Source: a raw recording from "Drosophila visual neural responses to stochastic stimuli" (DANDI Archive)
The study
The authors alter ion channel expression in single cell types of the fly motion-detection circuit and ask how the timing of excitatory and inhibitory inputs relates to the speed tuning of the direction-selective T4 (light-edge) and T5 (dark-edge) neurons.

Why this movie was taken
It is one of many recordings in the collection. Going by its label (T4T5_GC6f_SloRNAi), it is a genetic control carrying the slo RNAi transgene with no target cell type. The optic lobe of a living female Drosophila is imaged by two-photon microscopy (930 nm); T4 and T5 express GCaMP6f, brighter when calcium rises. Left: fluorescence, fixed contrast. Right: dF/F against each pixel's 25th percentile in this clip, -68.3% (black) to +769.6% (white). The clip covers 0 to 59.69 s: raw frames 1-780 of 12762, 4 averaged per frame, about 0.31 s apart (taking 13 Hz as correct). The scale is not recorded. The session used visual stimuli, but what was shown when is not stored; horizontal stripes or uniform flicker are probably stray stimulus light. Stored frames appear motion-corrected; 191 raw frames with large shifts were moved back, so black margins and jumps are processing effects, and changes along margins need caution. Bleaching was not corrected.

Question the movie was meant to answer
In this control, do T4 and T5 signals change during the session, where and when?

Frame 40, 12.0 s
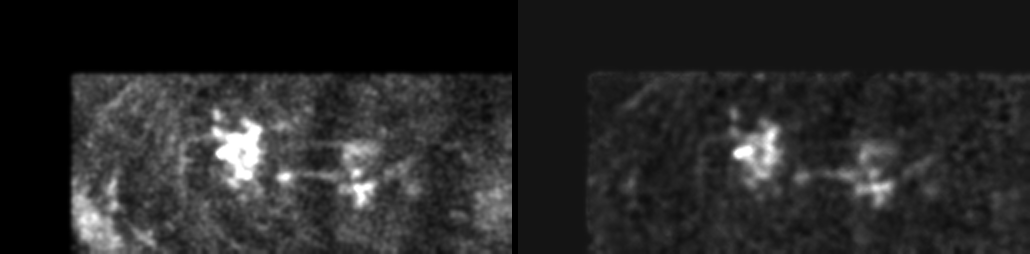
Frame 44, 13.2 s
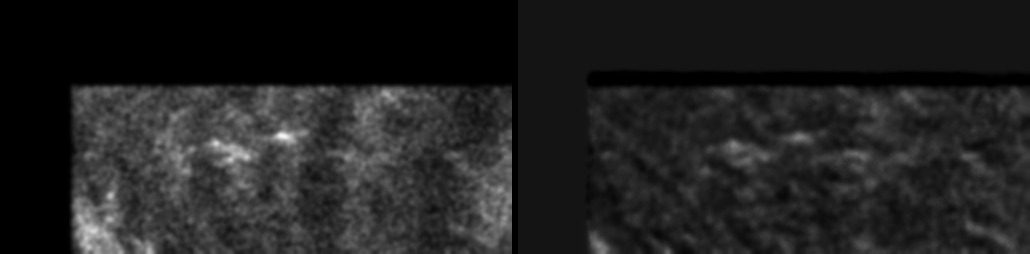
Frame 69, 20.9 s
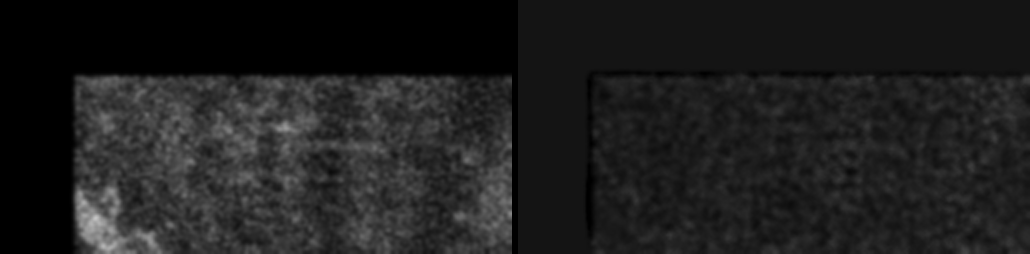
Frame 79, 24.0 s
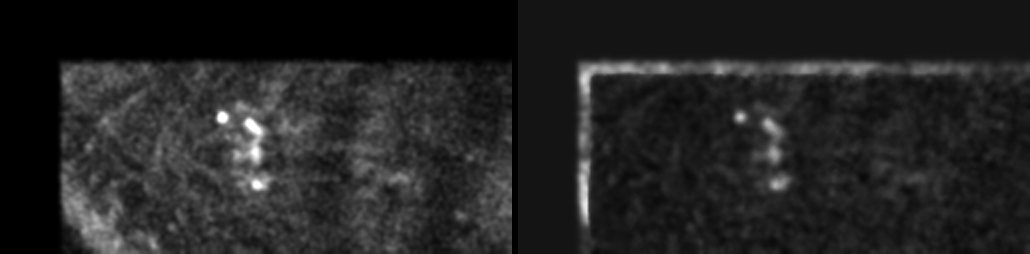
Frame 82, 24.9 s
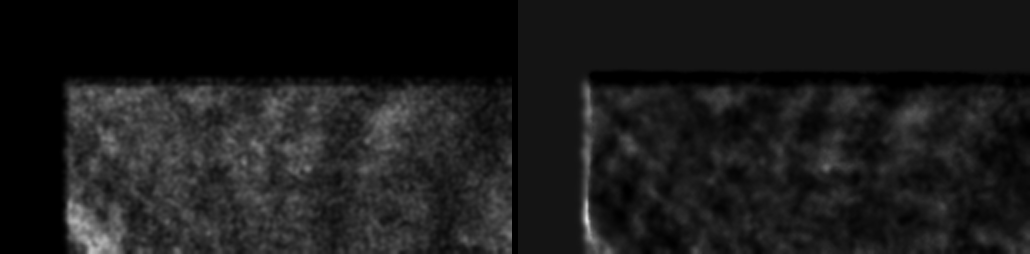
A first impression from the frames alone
Upward and downward responses occupy different depths of the neuropil, as separate direction layers would. Seen: the strong clusters of the upward events (11.7-12.0 s and 59.7 s) and the string at 23.7-24.0 s lie well away from the dark band. The downward events (34.2-34.8 s and the hooked neurite at 45.8 s) lie directly beside it. The dark band stays in nearly the same place, so tissue shift does not obviously explain the offset. Across the band, the partner sits at a roughly similar depth at 12.0 and 34.2 s. Known: T4/T5 axons sort by preferred direction into four lobula plate layers, while their dendrites are not layered in this way. Inference: the corner-tissue side may be lobula plate, with two direction layers resolved, and the far side a dendritic neuropil. The earlier notes said layers could not be assigned; this offset may allow it. A weaker branched neurite at the upward depth also lights at 34.2 s, so the separation is not complete.

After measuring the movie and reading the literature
Opposite motion lights adjacent fly brain layers
In five of six flies, nerve-activity waves travelling opposite ways across the image ran mainly along two neighbouring strips of a visual brain region, as expected from the known direction-sorted layers of motion-detecting nerve endings, although what the flies saw is not recorded.

What could not be tested comes first. There is no stimulus log, edge polarity or layer marker, and only about 6% of the recording is in the clip. So the cause, and the names of the layers, are inferred.

The pattern is real. In this movie the two clear upward waves lie 61 to 89 display pixels from the dark band; the two downward ones lie mainly 29 to 42 pixels from it. A fifth event, at 24 s, sits at the upward depth, but its own direction is not established (index 0.04). The balance of upward and downward signal is +0.8 to +0.9 in the outer strip and reaches -0.92 in the inner one, similar without alignment. The split is not clean: the 34 s wave also lights a weaker neurite in the outer strip, and the two downward waves differ from each other by 24 pixels.

The offset repeats in five of six movies, counting this one. Opposite-wave shifts averaged 41 pixels here and 28, 54, 41 and 46 in four other flies; same-direction shifts averaged 2 to 7, with none available in one fly. The sixth, rec_15982172, fails: 7 against 9. One oblique movie needed a different depth axis and is weaker without registration.

Could processing make this? Averaging four frames blurs time, not depth. Margins were excluded. Frame shifts are real, but the offset appears raw and under two registrations, and both strips light in the same frames. Excerpting leaves only a few waves per fly, so individual columns could bias any one movie.

The best explanation is T4/T5 terminals in adjacent, oppositely tuned lobula plate layers, at about 0.85. Four baseline peaks and a left-hand fibre fan with soma-like tissue on the right suggest layers 1 and 2 left of a gap and 3 and 4 right of it. The fan comes from the movie that failed the depth test, so I hold that assignment at about 0.65. The reader's idea of dendrites across the band is less favoured but open at about 0.25: that strip is not direction-split here, and timing does not decide.

The source paper could not be read. The nearest opened paper, PMC8769539, imaged the same terminals with the same indicator and reports direction-sorted layers; PMC5582866 states the layer order. Nothing biological is left as new. The finding is ordinary, and useful mainly for labelling raw clips that lack stimulus logs.

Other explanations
1. Two-layer reading right on the left, but the right strip is T5 dendrites in lobula (dark band = chiasm), about 0.25. For: no direction split at +32 in main, centroid shift 2 (-6 to 11); threads cross the band. Against: right lags left by 0.12 to 0.87 s in E1, but about zero in E3 (-0.10 to 0.21, one row 0.85), so no consistent lead or lag; retinotopic offset and 0.31 s frames make it weak. Right-strip shifts of -7 to -14 (other4) and -12 to -19 (other6) in several pairs, but other4 E5->E3 is +7 and other6 E2->E4 +18, not significant.
2. Motion, registration or averaging artefact, about 0.03. Offset persists raw and under two registrations, and both depths light in the same frames 112-114.
3. Edge polarity (T4 versus T5), not direction, sets depth, about 0.07. Both E1/E2 and E3/E4 could mix polarity, but it is unrecorded, so this is untested.
4. Chance recruitment of different columns, about 0.05. For: few waves, other4 contrary. Against: 5 of 6 movies.

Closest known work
Nearest: PMC8769539 (opened, passages): GCaMP6f in T4/T5 terminals, ON and OFF edges, four lobula plate layers with different direction preferences, A and B about front-to-back and back-to-front with diagonal spread, C and D up and down. Same: cells, indicator, direction-sorted layers. Differs: known stimuli, 14 flies.
PMC5047565 (opened, passages): maps of cardinal and diagonal directions in T4/T5 terminals, with overlap for diagonals. Differs: gratings, GCaMP5.
PMC5582866 (opened, passages): states layer 1 (most frontal) front-to-back, 2 back-to-front, 3 upward, 4 (most posterior) downward, citing Maisak 2013. Differs: mechanism study.
PMC3830704 (Maisak 2013): not readable, known by citation.
Left as new: nothing biological; only recovery of this order from clips without stimulus logs.

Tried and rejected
Whole-field map correlations: same-direction higher in main (E1E2 0.54, E1E5 0.53, E1E3 0.16), but E3E4 only 0.16, and other4 contrary (E1E3 0.64, E1E2 0.44); not relied on. First row-wise test in other4 gave E1->E3 +9 (2 to 18), which I first counted as a repeat; same-direction E1->E2 is +10 (0.5 to 20), so it is withdrawn. Other2: same-direction E1->E5 was +20 and opposite E5->E3 -14 unregistered; after registration +7 and -0.2. Calling all waves synchronous across all movies: withdrawn, since E2 and E4 are weak in other3. Left-right lag: uninformative. Corner tissue as dendrites: brightens before two upward waves but also at frames 88-89 and 112-114.

